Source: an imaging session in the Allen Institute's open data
# When the world slides forward: VIP interneurons in four visual areas of a mouse that pushes back

This mouse had no task, yet it answered one stimulus with an action. When a field of dots drifted towards its nose, as the world would if the animal were slipping backwards, it gave its wheel a short forward push on two trials in three. The opposite drift did almost nothing.

That push helps to separate things that usually arrive together in the cortex: seeing motion, moving, and becoming aroused. The recorded cells were VIP interneurons, often treated as a single channel that announces "the animal is active". Here they divided by area. In the rostrolateral visual area they preferred the motion that triggered the push, even when the wheel barely moved. In the primary visual cortex they responded promptly to self-started movements, were indifferent to the size of the triggered push, and then responded more strongly to the next field of dots.

## The cells and the experiment

VIP interneurons are inhibitory cells, named for the vasoactive intestinal peptide they make. Other work has shown that they inhibit somatostatin (SST) interneurons, which in turn inhibit both pyramidal cells and the VIP cells themselves. Active VIP cells can therefore release pyramidal cells from inhibition. They receive cholinergic input from the basal forebrain and become active during running (Fu et al., 2015, PMC4337686). In primary visual cortex they respond to faint gratings moving from front to back, and strong gratings suppress them (Millman et al., 2020, PMC7591255).

Calcium signals were imaged for 69 minutes in one five-month-old male mouse, 77 to 183 µm below the surface. There were 125 active cells: 31 in primary visual cortex (V1), 27 in the posteromedial area (PM), 24 in the lateromedial area (LM) and 43 in the rostrolateral area (RL). Each area was imaged at two depths, and cells visible at both are counted once.

The head-fixed mouse first saw small gratings, then two minutes each of large high-contrast gratings, a grey screen and a black screen. Then came 2,024 one-second trials of moving dots on black, half a second apart and in random order. A trial showed a wide field of dots, a small central patch, or the field with the patch moving in a conflicting direction. Coherence, the share of dots moving together, was 100% or 60%, and occasionally zero. Directions are named by the convention of earlier Allen Institute work, in which one screen faces the right eye. The mouse mostly sat and fidgeted, advancing only about seven metres in the session.

Responses below are changes in fluorescence, as a percentage of the resting level. They follow spiking with some delay. Shaded bands and error bars in the figures are standard errors.

## 1. Back-to-front motion triggers a forward push

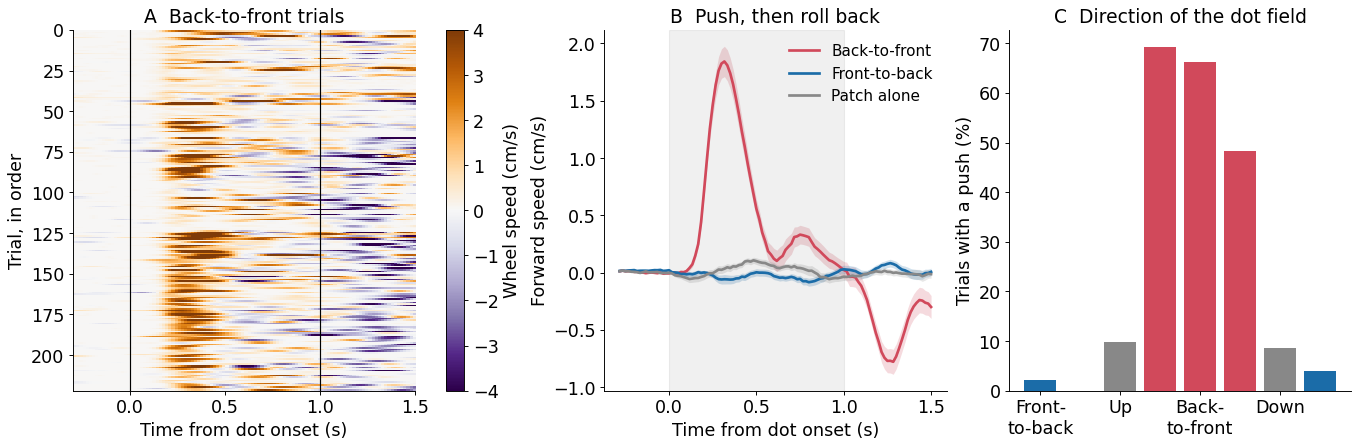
When the mouse was at rest, a back-to-front field made it advance the wheel by more than 2 mm on 147 of 222 trials (66%). The two neighbouring diagonals also worked. A front-to-back field did so on 5 of 233 (2%), and vertical motion on 9%. The push began 0.20 s after the dots appeared, with half of all latencies between 0.17 and 0.22 s. It typically covered 5.5 mm. About when the dots ended, the wheel rolled back by roughly a third of the distance gained.

The push needed a wide field. The patch alone, moving back-to-front or along the neighbouring diagonals, was followed by a push on only 5% of trials. It also did not habituate: its probability rose from 53% in the first half of the dot trials to 79% in the second. Two observations limit its specificity. Dots with no common direction drew a push on 6 of 25 trials, and the brief series of gratings produced no clearly direction-specific push.

The likeliest reading is a stabilising reflex. Wide-field motion towards the nose suggests that the body is sliding backwards (or, seen on one side only, turning), and a forward push could correct that. People likewise adjust their posture to optic flow (PMC6876183). A limb-driven wheel cannot tell us whether the mouse stepped or only leaned, and nothing here shows that the cortex is needed for the action.

## 2. Wide dot fields recruit nearly every VIP cell in V1

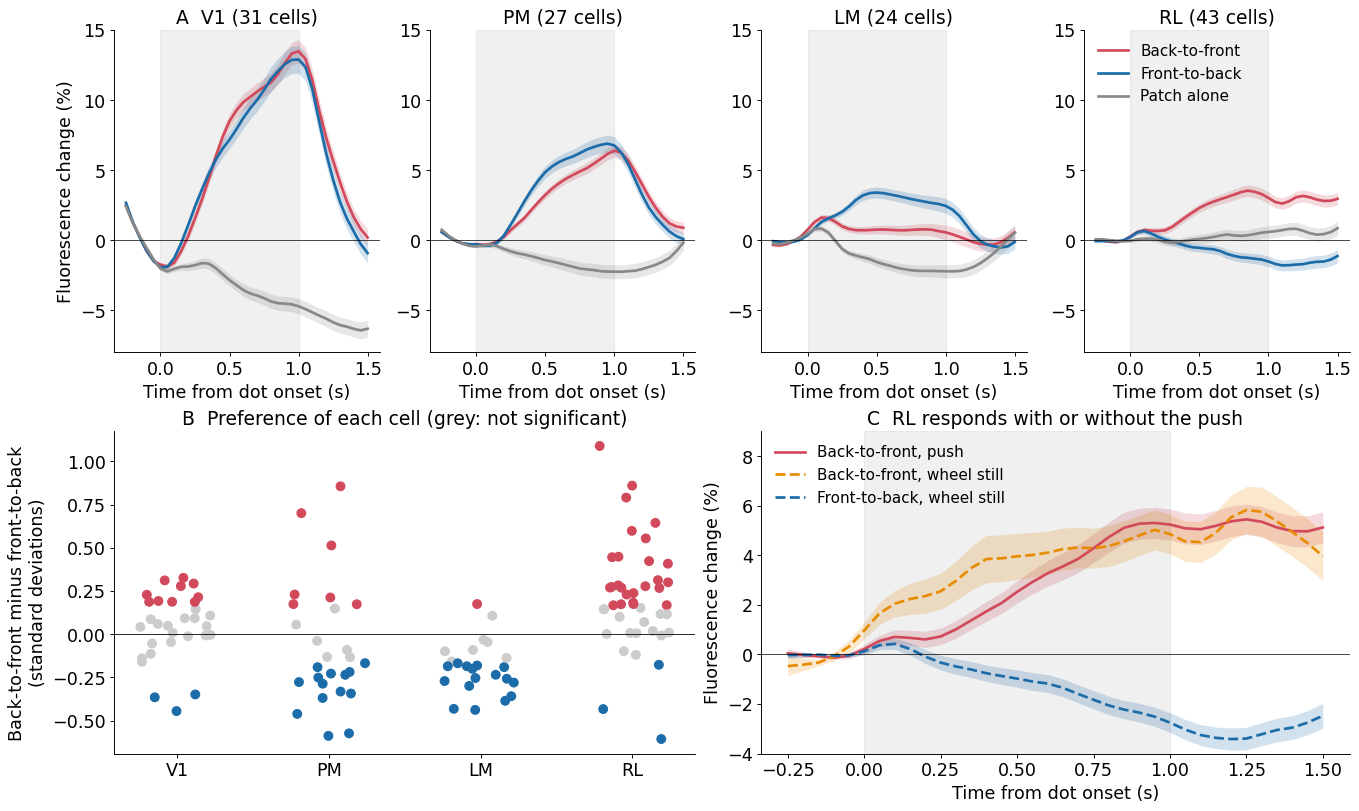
The field raised activity, compared with the patch alone, in 30 of 31 V1 cells, 24 of 27 PM cells and 19 of 24 LM cells. The average response was 9.8% in V1, 4.2% in PM and 2.5% in LM, and was detectable within 0.12 to 0.18 s. V1 cells kept climbing for the whole second. They still responded by 6.6% when the wheel stayed still. During the patch alone, activity in these three areas simply fell, partly because the previous response was fading.

V1 cells did not need the dots to agree. Incoherent dots drove them as well as fully coherent ones (14.7% and 13.8%), although 60% coherence was oddly less effective (9.5%). Much of their response probably reflects local motion, or the added light, rather than global flow. LM cells were more demanding: an unbroken, fully coherent field gave 8.1%, while 60% coherence and incoherent dots each gave about 2%.

These responses rode on a lowered floor. In LM and PM, mean activity during the dot trials was less than half of what it had been in front of the black screen. Each field lifted the cells briefly, but the stream of trials as a whole appears to have held them down.

## 3. VIP cells in RL prefer the direction that triggers the push

Averaged over directions, RL seemed not to respond at all (0.3%). The average hid a rise of 2.6% for back-to-front motion and a fall of 0.9% for front-to-back motion. Of the 43 RL cells, 25 significantly preferred back-to-front and only 3 preferred the reverse.

LM leaned the other way, with 16 of 24 cells preferring front-to-back and one preferring back-to-front. PM held both kinds, 14 and 7. V1 responded about equally to the two directions overall. On held-out single trials, the PM cells distinguished the two directions 85% of the time, RL 78%, V1 74% and LM 64%. Without a push, PM and RL stayed near 80% while LM fell almost to chance. VIP cells in PM and RL thus carry specific information about motion.

The obvious rival is that RL cells report the push. However, pooling each direction with its neighbouring diagonals, they rose by 4.2% on the 42 back-to-front trials with an almost still wheel, and by 3.7% on trials with a push. On still front-to-back trials they fell by 1.7%. Part of the rise on still trials was already under way at dot onset, but 2.5% remained without it. The preference survived allowance for eye movements and pupil size. It was present at both depths and was about five times larger in the cell bodies than in the surrounding tissue. It also carried over to gratings: 33 of the 43 cells leaned the same way.

The preference did have limits. Five cells supplied about half of it, and it halved between the first and second halves of the dot trials, while the push was becoming more reliable. It became detectable at about 0.26 s, just after the push began. It is therefore better read as a visual signal than as the command to move. A bodily contribution cannot be excluded, because about seven in ten of the "still" back-to-front trials held a forward twitch of a fraction of a millimetre.

The sign is unexpected. In other work, direction-selective cells in the general population of RL favour front-to-back motion at faster drift rates, a bias that depends partly on the retina (Rasmussen et al., 2020, PMC7012930). One guess reconciles the two results. Front-to-back motion may drive local pyramidal and SST cells hardest, and so inhibit the VIP cells, while the opposite motion lets them escape. If so, RL would be most disinhibited just when the visual scene says that the animal is losing ground.

## 4. V1 cells follow self-started movements but not the size of the push

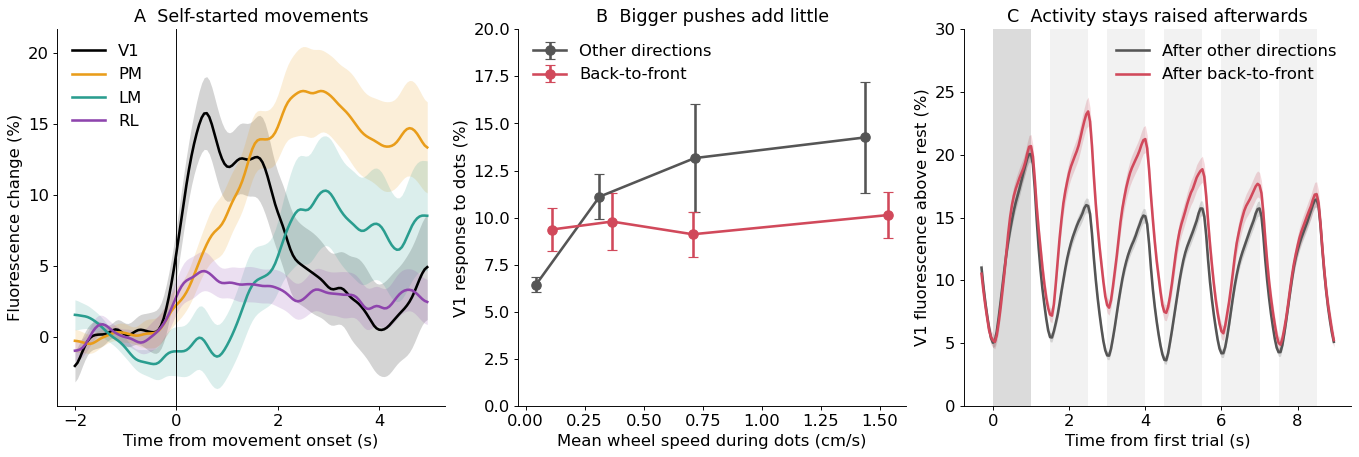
Before the dot trials, the mouse started moving of its own accord 41 times in front of a grey or mostly grey screen. VIP cells rose by 16% in V1, 17% in PM and 10% in LM, but on very different schedules. V1 reached half of its peak within about 0.2 s of the wheel beginning to turn. PM took about 1 s (95% interval 0.5 to 1.5 s) and LM about 2 s (1.3 to 2.7 s). By the time LM peaked, V1 had largely subsided. RL rose early, but by only 5%.

No area reliably anticipated the movement. Nor did VIP activity just before a back-to-front trial predict whether the mouse would push.

During the dots, the effect of movement depended on their direction. When the mouse moved during a field that seldom triggers a push, the V1 response doubled, from 6.5% to 13.1%. During back-to-front fields and their neighbouring diagonals, it stayed at 9 to 10% whether the wheel barely moved or was pushed hard. The contrast held after allowing for prior activity and pupil size (p ≈ 0.02).

V1's VIP cells therefore seem not to measure limb movement as such. Nor do they simply ignore reflexes: half of the movements during other directions began at about the latency of the push, and these came with the full increase. One guess is that the cells receive an all-or-none signal, like the cholinergic input that reports movement state to visual cortex (PMC11281783). Even the twitch on "still" back-to-front trials might switch it on, leaving a full push nothing to add.

The late rise in LM, which trails even the dilation of the pupil, suggests a second and slower influence. In PM the late rise partly reflected movement that carried on, and was less than half as large after brief movements. Neither proposed input was recorded.

## 5. One second of back-to-front motion enlarges the next response

The effect of back-to-front motion on V1, again including the diagonals, came mostly after the dots had gone. The next field evoked 13.7%, compared with 8.1% after other directions, an increase of about 70%. It was significant in 19 of 31 V1 cells and 15 of 27 PM cells. In V1 the second field's response was only slightly enlarged and the third's not at all, although fluorescence stayed raised until about eight seconds after the trigger. In LM the excess activity peaked one trial later than in V1, echoing that area's slow response to movement.

Because the trial order was random, the earlier stimulus must have caused this change. It was not simply relief from adaptation to one direction. A second back-to-front field was enhanced as much as a vertical one: each evoked nearly twice as much after back-to-front as after front-to-back motion. A front-to-back field, which adaptation should favour, gained least (12% against 10%).

Arousal is a plausible link. The pupil was 9% wider at the start of the next trial and recovered over several seconds. The mouse also fidgeted more, but allowing for pupil size and wheel speed left most of the effect. A smaller difference, about 10% against 6%, remained when the wheel stayed still on the next trial.

The sequence suggested by this mouse is that the body corrects first and the cortical state changes afterwards. If these VIP cells disinhibit their neighbours as they do in other experiments, an apparent slip would leave the visual cortex more responsive for a few seconds.

## 6. A small patch reshapes V1's response to the wide field

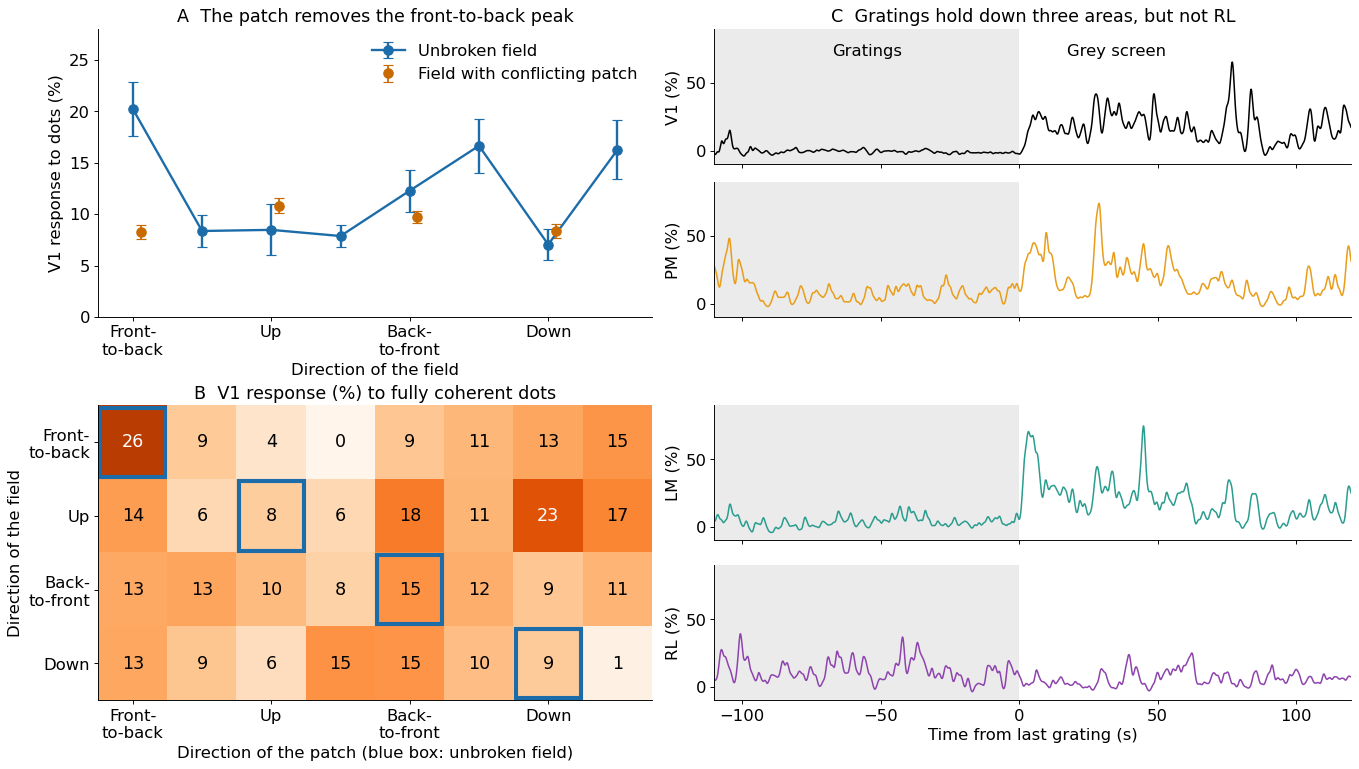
V1's apparent indifference to direction seems at odds with the known front-to-back preference of its VIP cells. But most fields contained the conflicting patch. When the field was unbroken, front-to-back motion was the best of the eight directions and evoked 19.8%. Adding the patch cut this to 7.9%. For the other three directions tested both ways, the patch made no difference on average (8.7% without it and 9.4% with it).

The loss was significant in 15 of 31 V1 cells, and none showed the reverse. It appeared in both halves of the dot trials, and when the wheel was still (14.1% against 5.9%). LM cells also responded less when the patch was present, 1.8% against 4.7% across the four directions.

The patch did not simply suppress, however. With fully coherent dots, its direction mattered to 26 of the 31 V1 cells. A front-to-back field evoked 26% when unbroken and anything from 0 to 15% with a patch. An upward field evoked 8% when unbroken but 23% with a downward patch. This dependence was not detectable at 60% coherence, with the patch alone, or in LM and RL.

Unbroken front-to-back flow is what an eye sees during forward travel through a stationary scene, and these cells may favour that pattern. More generally they may combine motion in the centre with motion around it, perhaps through direction-tuned pyramidal neighbours. That remains a guess. The finding was not predicted, and each fully coherent combination rests on 22 trials. The tuning was also irregular, with both downward diagonals giving large responses. And the patch both replaced the central dots and added a border, so it may partly have removed the preferred motion from the place where these cells look.

## 7. Gratings silence V1's VIP cells but leave RL's active

Large high-contrast gratings held the V1 population at its resting floor. Mean activity was about 0% during the gratings and 17% during the grey screen that followed. The gratings suppressed 27 of 31 V1 cells, and 26 of those were cells that the dots excited. Once an opening bout of movement had passed, they also suppressed 18 of 24 cells in LM and 17 of 27 in PM. Drowsiness does not explain this, since the pupil was slightly wider during the gratings, and the difference persisted when the mouse was still.

RL was again the exception. None of its 43 cells fell significantly below its grey-screen level, 12 were more active, and its mean was 12% during gratings against 6% during grey. This rise spanned the whole series; the average single grating produced a slight dip. RL also kept apart in its moment-to-moment fluctuations. Pairs of cells drawn from different areas among V1, PM and LM had correlations of 0.21 to 0.24, whereas pairs linking RL to those areas had 0.05 to 0.12.

The suppressed areas recovered at different speeds. Within the half-second gaps between gratings, 14 PM cells and 10 LM cells were already climbing, against only 3 in V1. After the last grating, LM regained its grey-screen level in 1.1 s, PM in about 1.6 s and V1 in about 3.7 s. LM then overshot to four times that level, while the wheel was still and the pupil was shrinking. This transition happened only once, but V1's slowness agrees with the repeated gaps.

Suppression by strong gratings is the standard result for V1. It is attributed to SST cells, which respond best at high contrast (Millman et al., 2020). Sparse dots may excite VIP cells without engaging that brake as fully. The climb between gratings could look like anticipation, but it was already present early in the series. Release from inhibition is the simpler account, in line with other work on ramping activity in passive mice (PMC13496207).

## What this session adds

In this mouse, the area that a VIP cell belonged to predicted much of its behaviour. V1 cells were easily driven by dots, deeply suppressed by gratings and quick to follow self-started movement. LM and PM cells followed movement slowly but escaped suppression quickly. RL cells stayed active through the gratings and favoured the motion that suggests a backward slip.

Each area was sampled at a single site, so some of these differences could reflect the part of the visual field that the site represents. The receptive-field maps were too patchy to settle that. SST and pyramidal cells were not recorded, so every statement about inhibition is an inference. The firmest results are the directional push, the opposite direction preferences of RL and LM, and the enlarged response that follows back-to-front motion. Together they show that a passively viewed stimulus can move the animal and change how its interneurons answer the next one.

